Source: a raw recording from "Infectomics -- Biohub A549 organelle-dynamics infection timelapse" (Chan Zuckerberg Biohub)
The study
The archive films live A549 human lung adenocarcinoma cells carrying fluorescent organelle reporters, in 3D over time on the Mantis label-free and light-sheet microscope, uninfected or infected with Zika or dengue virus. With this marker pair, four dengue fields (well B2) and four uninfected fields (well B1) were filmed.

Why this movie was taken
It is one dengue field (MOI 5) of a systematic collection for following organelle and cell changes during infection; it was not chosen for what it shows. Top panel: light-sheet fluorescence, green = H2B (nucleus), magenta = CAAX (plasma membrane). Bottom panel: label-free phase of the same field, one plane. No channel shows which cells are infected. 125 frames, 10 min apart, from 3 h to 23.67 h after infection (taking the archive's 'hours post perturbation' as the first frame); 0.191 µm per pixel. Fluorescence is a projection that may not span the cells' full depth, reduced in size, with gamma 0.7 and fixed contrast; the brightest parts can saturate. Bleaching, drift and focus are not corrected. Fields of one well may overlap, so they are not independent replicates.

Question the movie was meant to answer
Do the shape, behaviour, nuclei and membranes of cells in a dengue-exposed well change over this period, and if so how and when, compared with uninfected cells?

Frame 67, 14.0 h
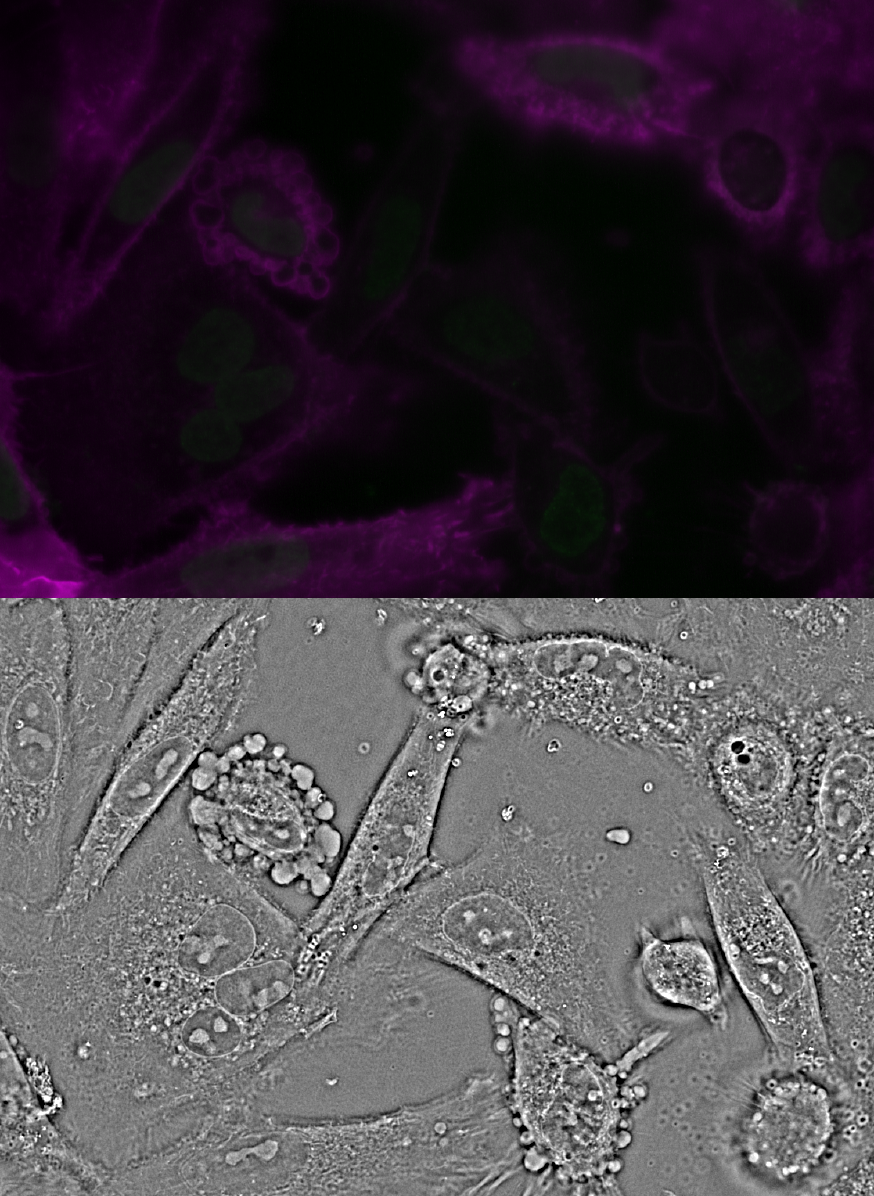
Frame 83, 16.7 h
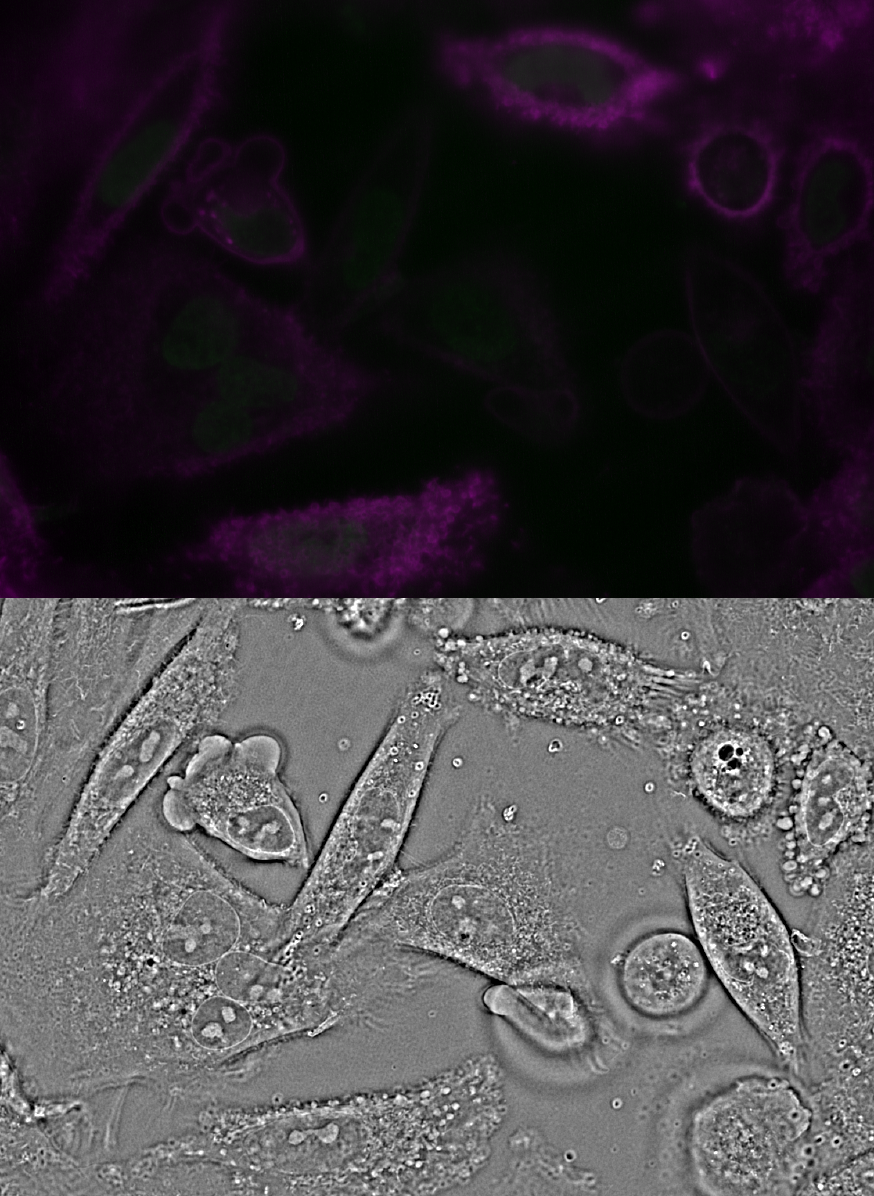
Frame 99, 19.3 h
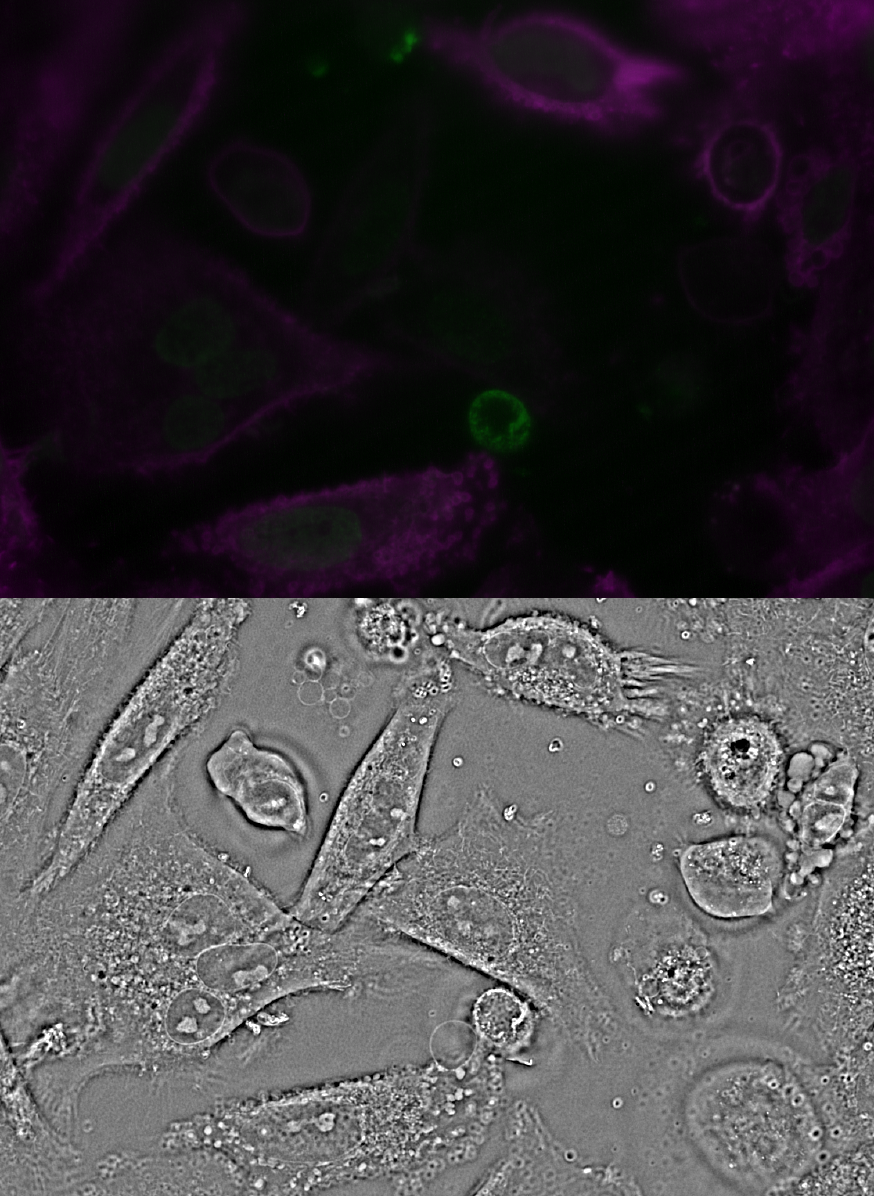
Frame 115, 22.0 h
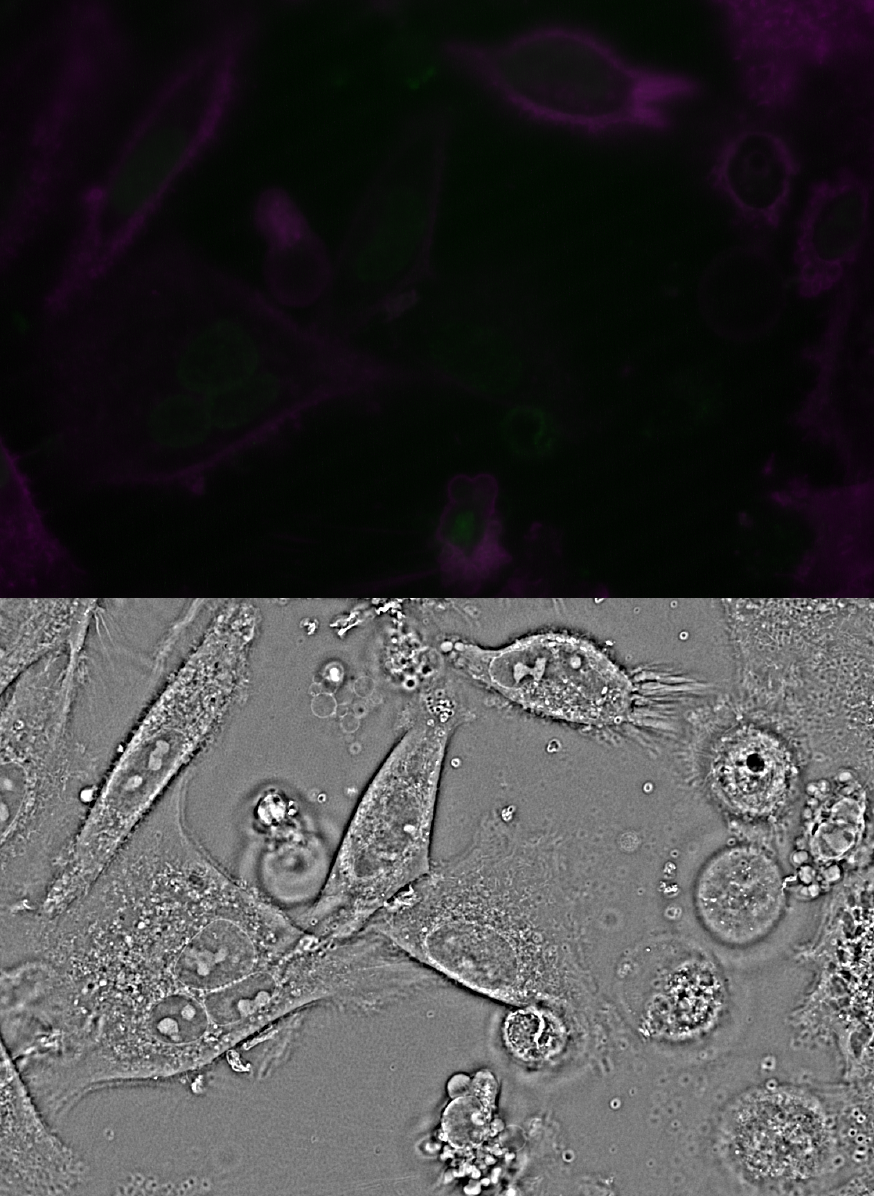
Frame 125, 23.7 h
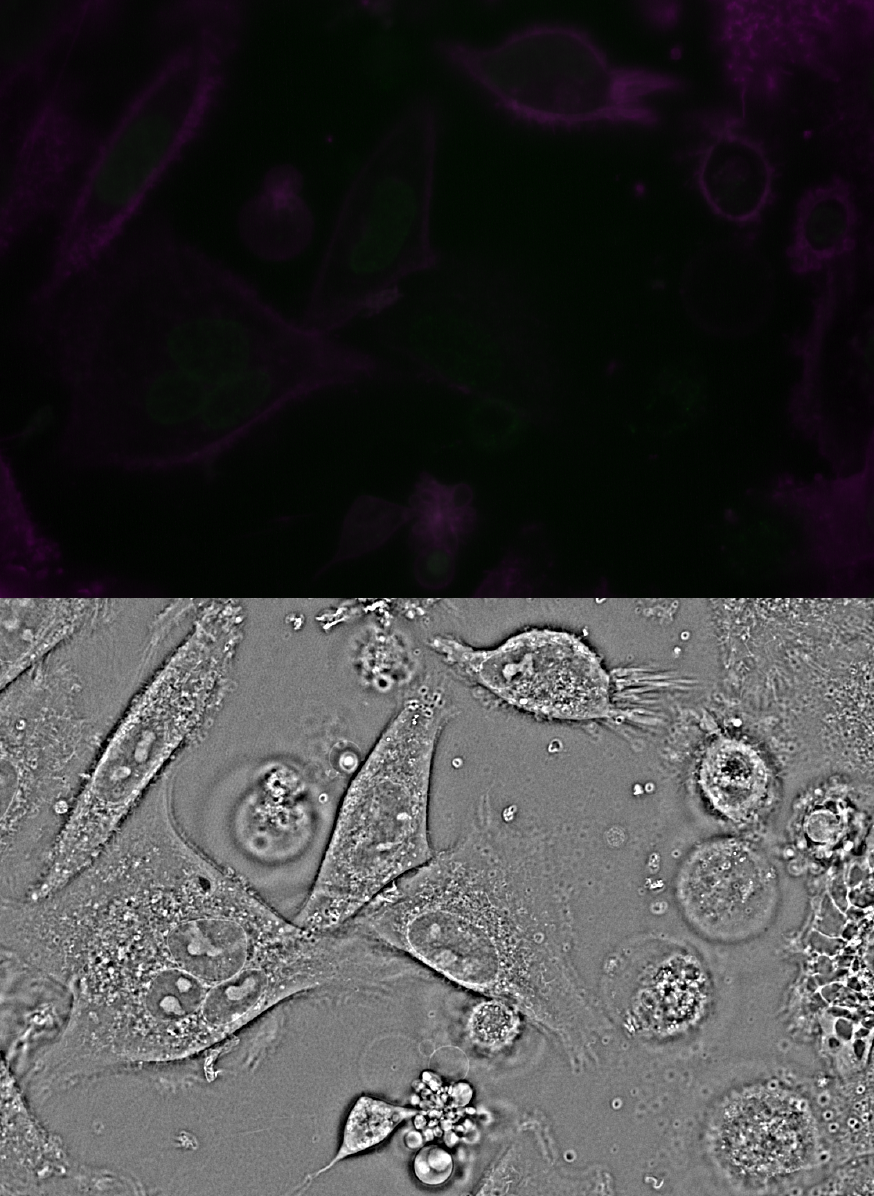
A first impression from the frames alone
Long after the cell collapsed, its H2B-channel signal switches on suddenly as a hollow ring, then fades over hours. Seen: almost no signal at 17.7 h, a bright patchy ring with a dark centre at 18.3 h, then a steady fade by 22 h. My notes measured about an eightfold rise between 17.8 and 18.0 h, above what the whole living nucleus showed at 14 to 15 h. Other remnants gain weaker signal, and the small angular cell loses its outline, within about the same hour. Known: fluorescent proteins can be quenched by acid, apoptotic chromatin can condense as a peripheral ring, and dead cells can become autofluorescent. Inference: membrane failure may expose an acidified corpse to neutral medium and unquench the remaining H2B tag, or oxidation may create autofluorescence. Either would make the flash a natural time stamp for membrane rupture. Unbleached chromatin rotating into the imaged depth remains possible.

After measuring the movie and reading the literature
A dead nucleus lights up after its membrane bursts
In a dengue-exposed well, the faded nucleus of one dead cell became about 15 times brighter in the nuclear-marker channel within 10 minutes of the cell bursting, then faded over about three hours, and three other dead cells or fragments showed weaker brightening around the time they burst.

Two limits come first. I found every event by its flash, so I cannot say what fraction of bursting cells flash. And nothing in the archive can test the mechanism.

One dead cell in the main movie lights up strongly. It detaches, blebs and collapses by about 15-16 h, and its nucleus stays faint until 17.8 h. Phase shows it swelling at f88-89 and losing its cytoplasm at f90. The membrane marker, a clear ring at f89, is faint at f90 and gone at f91. Between f90 and f91 the integrated nuclear signal rises 15- to 17-fold, peaks at f93 and fades with a half-time of about 45-60 min. Field background and magenta do not step. The dim ring at f90 already has the bright ring's place and shape, so depth is unlikely for this cell, though the projection means it is not ruled out.

Three weaker events in dengue fields fit the same order. The small angular cell ruptures at about f92 and brightens over f91-95, its first slight rise being a frame early. A corpse in 000000 ruptures at about f110 and brightens at f111-114. In 001000 an apoptotic body becomes a ghost at f120 and its pellet lights up at f121. So 4 of 4 flashes judged in phase sit within about two frames of rupture, but sharp CAAX loss backs this in only 1 of 4. Two more remnants brighten without a timed rupture. The two control fields show rounded, blebbing cells but no clear rupture, so a role for dengue is untested.

The first reader's link to membrane failure is supported as an association. Its acid-unquenching mechanism is disfavoured: the main flash is about seven times that nucleus's last living signal and 8% of frame 1, although comparing projections of differently shaped nuclei weakens this. I infer exchange with the medium, by a solute reaching DNA or tag, or a dark tag restored. Flash size against original brightness was inconsistent (8%, 2.4%, 20%) and supports neither clearly. Autofluorescence confined to green remains possible.

The nearest opened paper, PMC8720079, uses an added dye that stains nuclei at lysis. PMC11026395 shows biliverdin entering permeabilised cells and restoring a tag. What is left as new is a similar gain with no dye on record. Caution follows: a late rise in this nuclear channel need not mean living H2B signal. Deciding needs the tag, the medium recipe, untagged cells, spectra and a phase-first count of ruptures.

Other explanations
1) Acid-quenched tag released to neutral medium (the first reader's first idea). Timing fits. Against: the main flash is about 7x the same nucleus's last living level, so a late quench alone cannot supply it, unless the projection undercounted the living nucleus or earlier 'bleaching' was partly reversible. Disfavoured, not excluded; about 10%.
2) Autofluorescence from oxidation (the first reader's second idea). No magenta rise, chromatin-like pattern, hours-long fade; a green-only emitter is not excluded. About 15%.
3) Chromatin moving into the imaged depth. Main corpse: ring in the same place and shape at f90 and f91 argues against it. The three weaker events have no such test, and the 001000 pellet moves. About 8% for the main event, higher for the weak ones.
4) Condensation alone. Integrated signal rises at near-constant area; rejected for the main corpse.
5) Illumination, saturation or display step: rejected.
6) Dengue-specific effect: untested. Cells bleb and round up in both control fields too; light damage is possible.

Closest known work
Nearest opened: PMC8720079 (passages). SYTOX Blue nuclear staining marks lysis in apoptosis-driven secondary necrosis. Same: nuclear signal gained when the membrane fails. Differs: dye added deliberately, measured by flow cytometry. Left as new: a similar gain in a reporter channel with no dye on record.
PMC11026395 (passages): biliverdin enters poorly in live cells, enters permeabilised cells and restores a bleached non-covalent near-infrared tag. Differs: engineered tag and added biliverdin; the tag here is unknown. It also reports biliverdin background fluorescence in untransfected permeabilised cells, which would be a non-tag source.
Not opened, seen only in search results: PMC8289853, PMC5752838 (membrane permeabilisation in cell death); PMC10742873 (autofluorescence of senescent cells).
No paper found in these few searches reports an H2B reporter rebrightening at rupture.

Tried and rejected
Automated screens for sudden green rises recovered the main flash, the small angular cell and the 000000 corpse; the 001000 body came only from the second screen. Most other hits inspected were nuclei or debris moving into view. Not inspected in the controls: hits at f42 and f101 of 001001 and f84-86 of 000000, all with strong magenta signal. Control hits at f77 and f93 of 001001 were debris; f42, f50 and f102 of 000000 were debris or nuclei in cells that kept a membrane outline.
A first backward track jumped to a neighbour's nucleus and was replaced. The left corpse in the main movie gave no clear flash, but its rupture was not timed. The overlap test failed its purpose: a control field scored 0.97. Early bleaching of the living nucleus is only loosely like the flash's fade (half-times roughly 20-90 min), so it does not identify the emitter.

